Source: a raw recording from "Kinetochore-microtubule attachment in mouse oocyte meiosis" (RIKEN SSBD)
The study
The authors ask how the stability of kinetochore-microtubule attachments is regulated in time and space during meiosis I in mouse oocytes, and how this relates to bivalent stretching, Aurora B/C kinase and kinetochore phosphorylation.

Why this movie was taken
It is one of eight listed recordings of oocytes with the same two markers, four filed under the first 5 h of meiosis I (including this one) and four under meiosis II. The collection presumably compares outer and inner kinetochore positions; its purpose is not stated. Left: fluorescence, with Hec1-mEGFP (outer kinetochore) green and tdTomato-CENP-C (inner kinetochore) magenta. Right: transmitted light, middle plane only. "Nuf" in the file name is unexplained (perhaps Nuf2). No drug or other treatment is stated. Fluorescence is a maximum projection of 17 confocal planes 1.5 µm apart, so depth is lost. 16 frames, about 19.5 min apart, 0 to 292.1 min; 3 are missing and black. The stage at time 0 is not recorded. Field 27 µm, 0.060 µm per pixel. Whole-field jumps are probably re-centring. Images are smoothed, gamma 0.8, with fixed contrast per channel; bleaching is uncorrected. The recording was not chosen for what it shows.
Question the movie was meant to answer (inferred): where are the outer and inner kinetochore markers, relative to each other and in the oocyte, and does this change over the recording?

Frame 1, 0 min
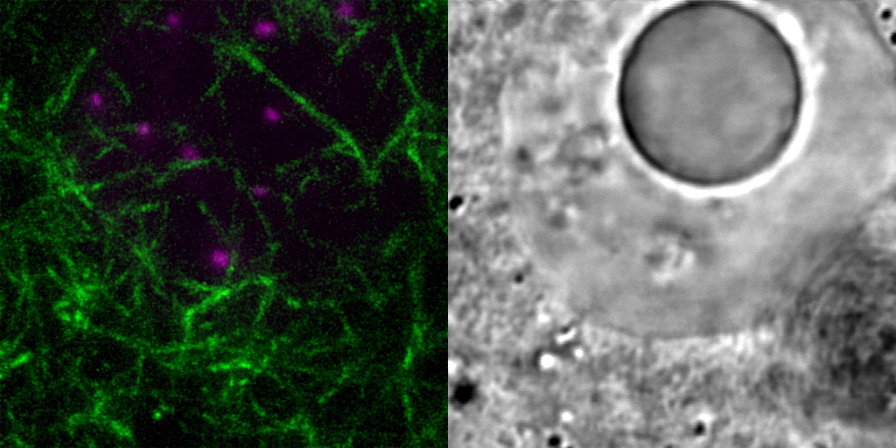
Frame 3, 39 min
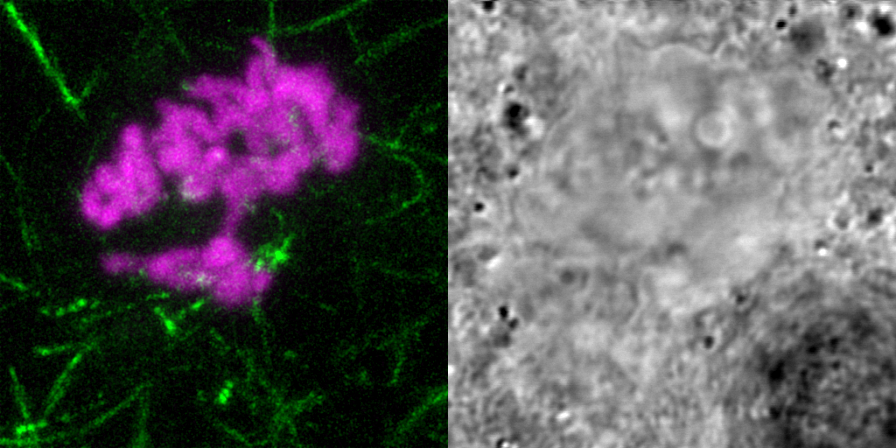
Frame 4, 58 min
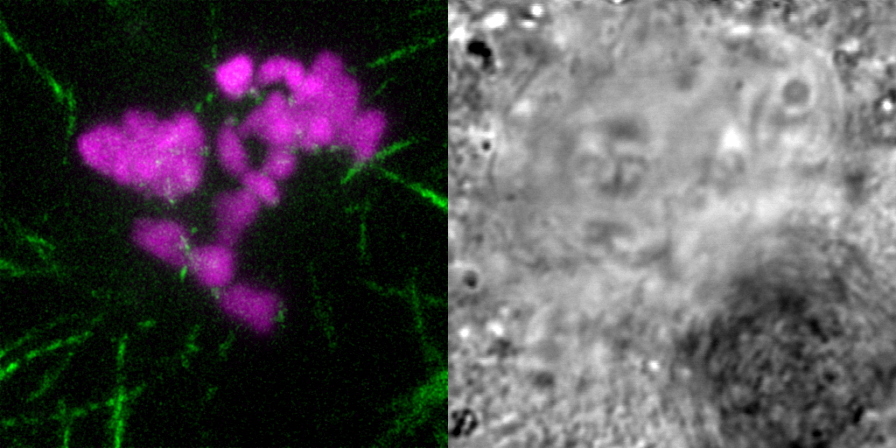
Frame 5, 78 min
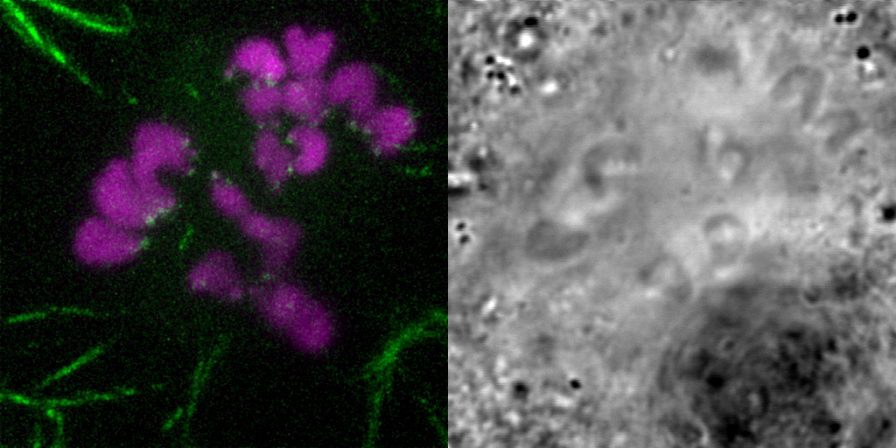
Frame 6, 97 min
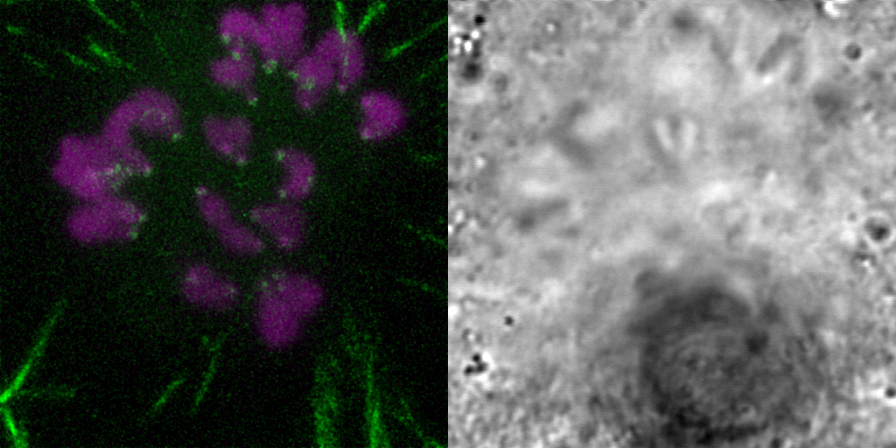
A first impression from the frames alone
Hec1 decorates cytoplasmic filaments strongly but shows no resolved fibres in the zone where the spindle forms. Seen: Hec1 outlines crisp filaments outside the chromosome zone until at least 214 min. Among the bivalents, where spindle microtubules should be densest, it gives only kinetochore spots and an even haze, even when many bivalents share one axis. Established: Aurora B/C phosphorylation of the Hec1 tail lowers microtubule affinity. Guess: excess Hec1 may be kept off microtubules near chromosomes by a kinase gradient, so the reporter may mark a zone of low Hec1 affinity, which touches directly on the study's theme. Alternatives are dense microtubules that cannot be resolved in projection, competition from other spindle proteins, or filaments that are not ordinary microtubules.

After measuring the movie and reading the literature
Hec1 lights cytoplasmic filaments; spindle zone shows haze
In six of six mouse-oocyte movies a fluorescent kinetochore protein (Hec1) paints bright threads or rods in the cytoplasm, while the spindle region shows mostly kinetochore dots and a smooth glow; that glow is brighter than the cytoplasm, so these images do not show that the protein is kept off spindle microtubules.

First, the limits. Whether Hec1 is kept off spindle microtubules needs a tubulin marker, an Aurora inhibitor or Hec1 mutants. None is in these movies, so cause is untested throughout, and the statements below cover six movies only.

Hec1 is the kinetochore's microtubule-binding subunit. Here it also marks a network of filaments in the cytoplasm from time 0. Later, where the spindle should be, it gives kinetochore dots and an even glow.

The contrast is real and repeats: bright filaments or rods outside, mainly dots and glow inside, in 6 of 6 movies. In meiosis I, filament area is larger outside the chromosome zone in 28 of 35 scored frames; 7 of 35 go the other way, partly because threads cross above, below or within the spindle. Filaments as bright as the peripheral ones would have been detected in the zone, 20 of 20 times at amplitude 50, but fibres at 20 or below mostly would not.

The projection could produce much of this. A maximum projection over 24 um shows isolated filaments crisply and merges crowded ones into a haze. A maximum projection can also place peripheral threads over the chromosomes. Display offset, smoothing and gamma distort ratios.

The kinase-exclusion reading is not shown. The glow exceeds the surround in all six movies: 2.6-5.9 times in meiosis I and 5.0-6.6 times in meiosis II, where the CENP-C channel rises only 1.3-1.8 times. So total Hec1 is not depleted from the spindle region. But this does not give label per microtubule, and several results count against my own reading. In meiosis I the red channel is enriched about as much as green in several frames. The glow rises as filaments disappear in only 2 of 4 movies. Filament density rises with distance from chromatin in 3 of 4 after 135 min, as either a gradient or simple displacement would predict.

At 0.5 I favour excess reporter on sparse or bundled cytoplasmic microtubules and on unresolved spindle microtubules. That either structure is microtubule-bound is inferred. Unequal binding through a limited pool or competition (0.15), an Aurora gradient (0.15), unbound Hec1 (0.12) and Hec1 polymers (0.08) remain.

The source paper could not be opened; the record is silent. The nearest opened paper expressed Hec1-GFP in mouse oocytes; the passages read do not compare cytoplasmic filaments with the spindle. What is left as new is descriptive. The practical value is a caution: in these recordings the reporter is not confined to kinetochores.

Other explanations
1. Aurora B/C gradient lowers Hec1 affinity near chromosomes (first reader): 0.15, untested. For: established tail phosphoregulation (PMC7054225); filament fraction rises with distance from chromatin in 3 of 4 MI movies after 135 min. Against: haze is above, not below, the surround in all 6 movies; filaments also vanish from the far parts of the field in 2 of 4; filaments overlie chromosomes in L24 and L25 (projection caveat). The distance profile is equally expected if the spindle displaces cytoplasmic filaments.
2. Unequal binding not caused by Aurora: a limited pool held on a few long-lived bundles, or competition in the spindle: 0.15, untested. For: thick bright rods late and in MII. Against: nothing decisive.
3. Haze is mainly unbound Hec1 in an organelle-poor zone: 0.12. For: even texture; red enriched to a similar degree in several MI frames. Against: in MII green enrichment is about three times that of red, with unequal black points a caveat.
4. Filaments or rods are Hec1/Nuf2 polymers or aggregates, not microtubules: 0.08, untested. For: short thick near-saturated rods late and in MII. Against: the curved network at 0-20 min looks like an interphase microtubule array.
Saturation does not create it: at most 0.1 % of green pixels in the main movie. Filaments and haze share frames, so bleaching or focus drift alone cannot create the contrast.

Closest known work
Nearest opened: PMC12056248. Mouse oocytes injected with Hec1-GFP mRNA (wild type, S69A, S69D), imaged with tubulin at metaphase II. Same: cell and reporter. Differs: no cytoplasmic filament versus spindle comparison in the passages read; its Fig 4A caption suggests images where decoration might be seen. Left as new: only the live description of filaments against haze in these movies; no mechanism.
PMC7054225 (opened): Hec1 tail review; phosphorylation lowers microtubule affinity. Same: proposed mechanism. Differs: no cytoplasmic decoration in passages read.
PMC12214816 (opened): NDC80 WT/9D/9A in mouse oocytes; spindle shape and kinetochore levels; no filament result in passages read.
PMC7253481 (opened): Ndc80/Nuf2 constructs, Kitajima laboratory; no such report in passages read.
PMC3659288 (opened): 9A-Hec1-GFP in mouse oocytes; no filament report in passages read.
PMC3030568 (opened): tagged Hec1 in human cells, kinetochore localisation; no cytoplasmic filaments in passages read.
PMC13132258 (abstract only): Ndc80 at microtubules in neurons, same general kind.
PMC5626551 (abstract only): in fly oocytes Aurora B releases Ncd for microtubule binding near chromosomes; opposite sign.

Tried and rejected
Filament-to-haze transfer: holds in 2 of 4 MI movies, flat in 1, falls then partly recovers in 1, so not used as support. Red/green comparison as proof of Hec1-specific enrichment: supported in 2 of 2 MII movies, not in MI. Orientation in the haze: no fibre direction in main; MII values were cut off, so nothing is claimed. Vertical streaks seen by eye in MII L7 were not measured. Automatic filament count in MII is partly kinetochores and was not used. Automatic masks in frames 1-2 pick the filament network; left out. The late L24 haze values were cut off. The last three literature searches were refused, so oocyte cytoplasmic microtubules, Ndc80 cooperativity and spindle partitioning were not searched.

